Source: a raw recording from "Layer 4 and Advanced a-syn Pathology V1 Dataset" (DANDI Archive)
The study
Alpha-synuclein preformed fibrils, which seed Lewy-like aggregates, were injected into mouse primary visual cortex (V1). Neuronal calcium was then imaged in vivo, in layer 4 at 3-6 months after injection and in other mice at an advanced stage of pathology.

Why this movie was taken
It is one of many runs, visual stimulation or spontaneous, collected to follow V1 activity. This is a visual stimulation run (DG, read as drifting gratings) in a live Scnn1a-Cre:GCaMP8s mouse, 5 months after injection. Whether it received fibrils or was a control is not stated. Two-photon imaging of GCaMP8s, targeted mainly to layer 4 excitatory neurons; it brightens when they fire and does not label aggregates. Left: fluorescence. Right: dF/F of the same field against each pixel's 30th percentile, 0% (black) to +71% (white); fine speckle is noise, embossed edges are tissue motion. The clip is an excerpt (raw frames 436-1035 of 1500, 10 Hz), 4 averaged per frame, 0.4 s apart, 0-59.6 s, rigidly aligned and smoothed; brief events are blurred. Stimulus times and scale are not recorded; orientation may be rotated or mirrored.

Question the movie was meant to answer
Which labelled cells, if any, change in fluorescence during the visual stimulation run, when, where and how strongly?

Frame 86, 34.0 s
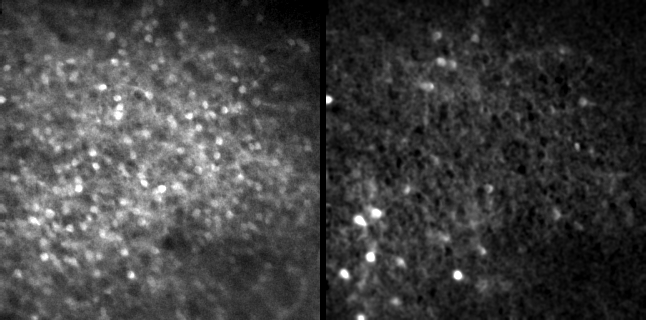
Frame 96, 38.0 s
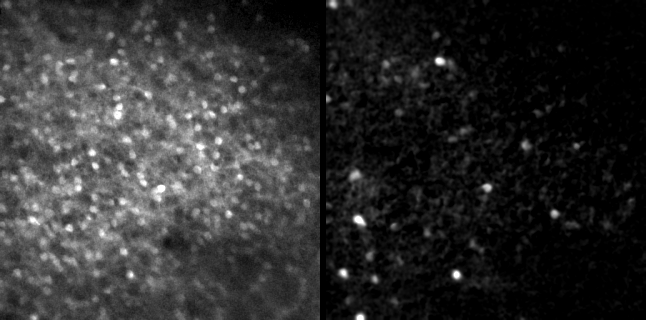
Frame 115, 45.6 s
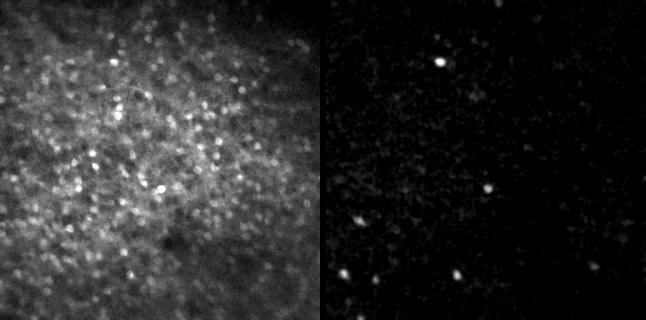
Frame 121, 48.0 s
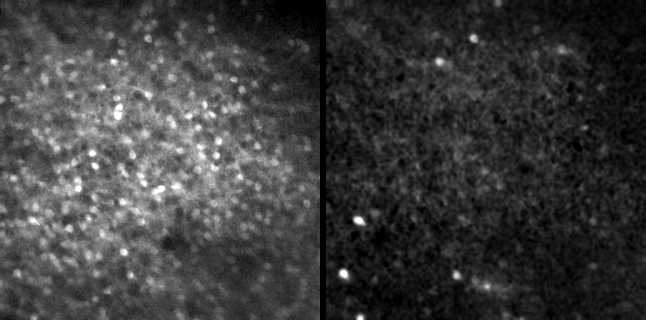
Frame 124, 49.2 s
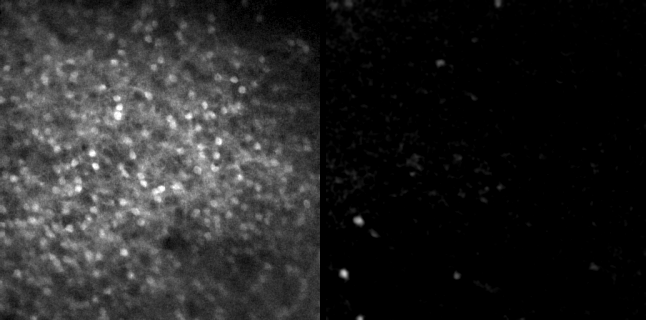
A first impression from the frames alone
A neuron stays active for about 29 s, even while the surrounding population is silent. The frames show this soma raised from 30.4 s to the end. It stays clearly raised at 38.8 s and through the 49.2-54.4 s quiet spell, when neuropil and most somata are at or below baseline. Earlier measurement put its swings between about +30% and +95%, with repeated climbs. GCaMP8s usually decays much faster than this, so repeated firing is likelier than slow clearance. Sparse layer 4 cells usually follow phasic drive, so firing that ignores the local quiet state is notable. Strong input, unusual excitability, impaired calcium handling or a different cell type are all possible. Treatment is unknown, so a synuclein link is only a guess.

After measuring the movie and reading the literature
Mouse visual neuron stays active for 29 seconds
One nerve cell in a mouse's visual cortex switched on and stayed bright for the last 29 seconds of a one-minute clip, most likely because it kept firing; four other cells switched on within four seconds of it, but only one of them clearly rose and fell with it.

What failed or could not be run comes first. Stimulus times, behaviour, treatment, spikes and the full 150 s run are not available here, so the cause is untested. Cell A is not significantly locked to the grating rhythm (p=0.13 and 0.25). The idea of a coherent five-cell group mostly failed: beyond the whole-field signal, active control cells match 3 of the 4 candidate partners.

The cell itself is real, 1 of 321 regions in one clip. It is silent for 30 s, jumps by half its resting brightness in one 0.4 s frame at 30.4 s, and stays between about +27% and +100% until the clip ends. The image neither refocuses nor drifts and inactive cells do not do the same.

Could processing have made it? Averaging 4 raw frames and rigid alignment cannot create a 29 s step in one soma; averaging can hide brief pauses and blur fast falls. I used the left panel with my own baseline, so the 30th-percentile display does not matter. The excerpt does limit the claim: the episode is cut off, so 29 s is a minimum, and what happened before and after is unseen.

Repeated firing is the best reading. There are nine fresh rises, and in the spontaneous run of the same field the same soma made two brief events that halved in 0.8-1.2 s. Falls within the episode are slower (half in 1.6-7.2 s), which continued firing explains but a temporary clearance change could also give.

'Ignoring its neighbours' is half right. Its floor stays up in 23 of 23 quiet frames, yet it follows the whole field weakly (r=0.35) and steps up at the field-wide rise at 34.0 s. Four other cells switch on within 4 s of it, a clustering of 5 of 10 sustained onsets (p=0.034, chosen after looking). Only C clearly shares its fast fluctuations, above all 24 active controls; B is marginal, D and E are not. Sustained cells are not in excess at any moment (p=0.34).

It is not unique. Cells raised for most of a 20 s window occur in 4 of 5 other movies, most in a grating run of mouse 1095 (10 of 271), fewest in the spontaneous clips (1 of 301, 0 of 416). Brightness and activity differ between movies, so I draw no grating-against-spontaneous conclusion.

By-product: 4 of 4 grating clips carry a 4.0 s rhythm and 0 of 2 spontaneous clips do, inferred to be the grating cycle.

Nearest opened paper: PMC8376248, coactive groups in mouse visual cortex. What is left as new is one example in layer 4-targeted cells. A synuclein link is a guess.

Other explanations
Probabilities overlap where causes can act together.
1. Grating drive contributes: about 35%. For: 4 of 4 grating clips carry a 4.0 s rhythm in the cells (2.96-4.97 x neighbouring frequencies) and 0 of 2 spontaneous clips do (0.72, 0.91). I infer that this is the stimulus cycle; the record does not state it. Against: A's own 4 s locking is not significant (p=0.13; p=0.25), and A was quiet through the same rhythm for 30 s. Stimulus times would be needed.
2. Impaired calcium clearance: about 6%. Against: fast decays of the same cell in the other run, fresh rises. For: slower falls within the episode. A temporary change is not excluded.
3. Focus, drift, neuropil, saturation or processing: about 2%.
4. Hyperexcitability from synuclein pathology: about 5%. For: aggregate-bearing motor-cortex neurons are hyperexcitable in slices (PMC11733020). Against: A quiet for 30 s here and for nearly all of the spontaneous clip. Treatment and aggregates unknown, so untested.
5. A different cell type: about 5%, untested. F0 of 756-776 units in both runs.
6. A neuron uncoupled from its neighbours: about 25%. For: floor stays up in 23 of 23 quiet frames; only 1 of 4 candidate partners stands out. Against: weak positive correlation with the whole field (0.35) and a large step at the field-wide rise at 34.0 s.

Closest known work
Nearest opened: PMC8376248 (passages), coactive neuron groups in layer 2/3 of awake mouse visual cortex, spontaneous and with 2 s gratings. Same: mouse visual cortex, two-photon, coactive cells. Differs: layer 2/3, stability over weeks; no 29 s single-cell episode in the passages read. Left as new: only one such episode described in a layer 4-targeted GCaMP8s mouse.
PMC8643497 (passages): seeded a-synuclein, cortex in vivo; larger transients, unaltered transient kinetics. Differs: striatal seeding, nine months.
PMC13171287 (passages): weakly and strongly population-coupled neurons in macaque V1/V4; coupling can change with condition. Differs: species, spikes.
PMC11733020 (passages): hyperexcitable aggregate-bearing M2 layer 5 neurons. Differs: slices.
PMC10060165 (passages): jGCaMP8s is the slow-decay member of a fast family; I read no exact mouse decay value for it.
PMC5766587 (not opened; abstract): firing in isolated mouse somatosensory cortex fluctuates on scales up to tens of seconds. Differs: reduced preparation.

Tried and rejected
Saturation, refocus, drift and neuropil as causes. Slow clearance as the whole explanation. 4 s locking of cell A: not significant, although the same test finds the rhythm in the population of 4 of 4 grating clips. Excess of simultaneously sustained cells: not found (p=0.34). A coherent five-cell group: my first reading, cut back because active control cells match 3 of 4 partners. Registration of other6 failed. Rise phases of other cells peaked in one bin early but not in the second half, so not used.

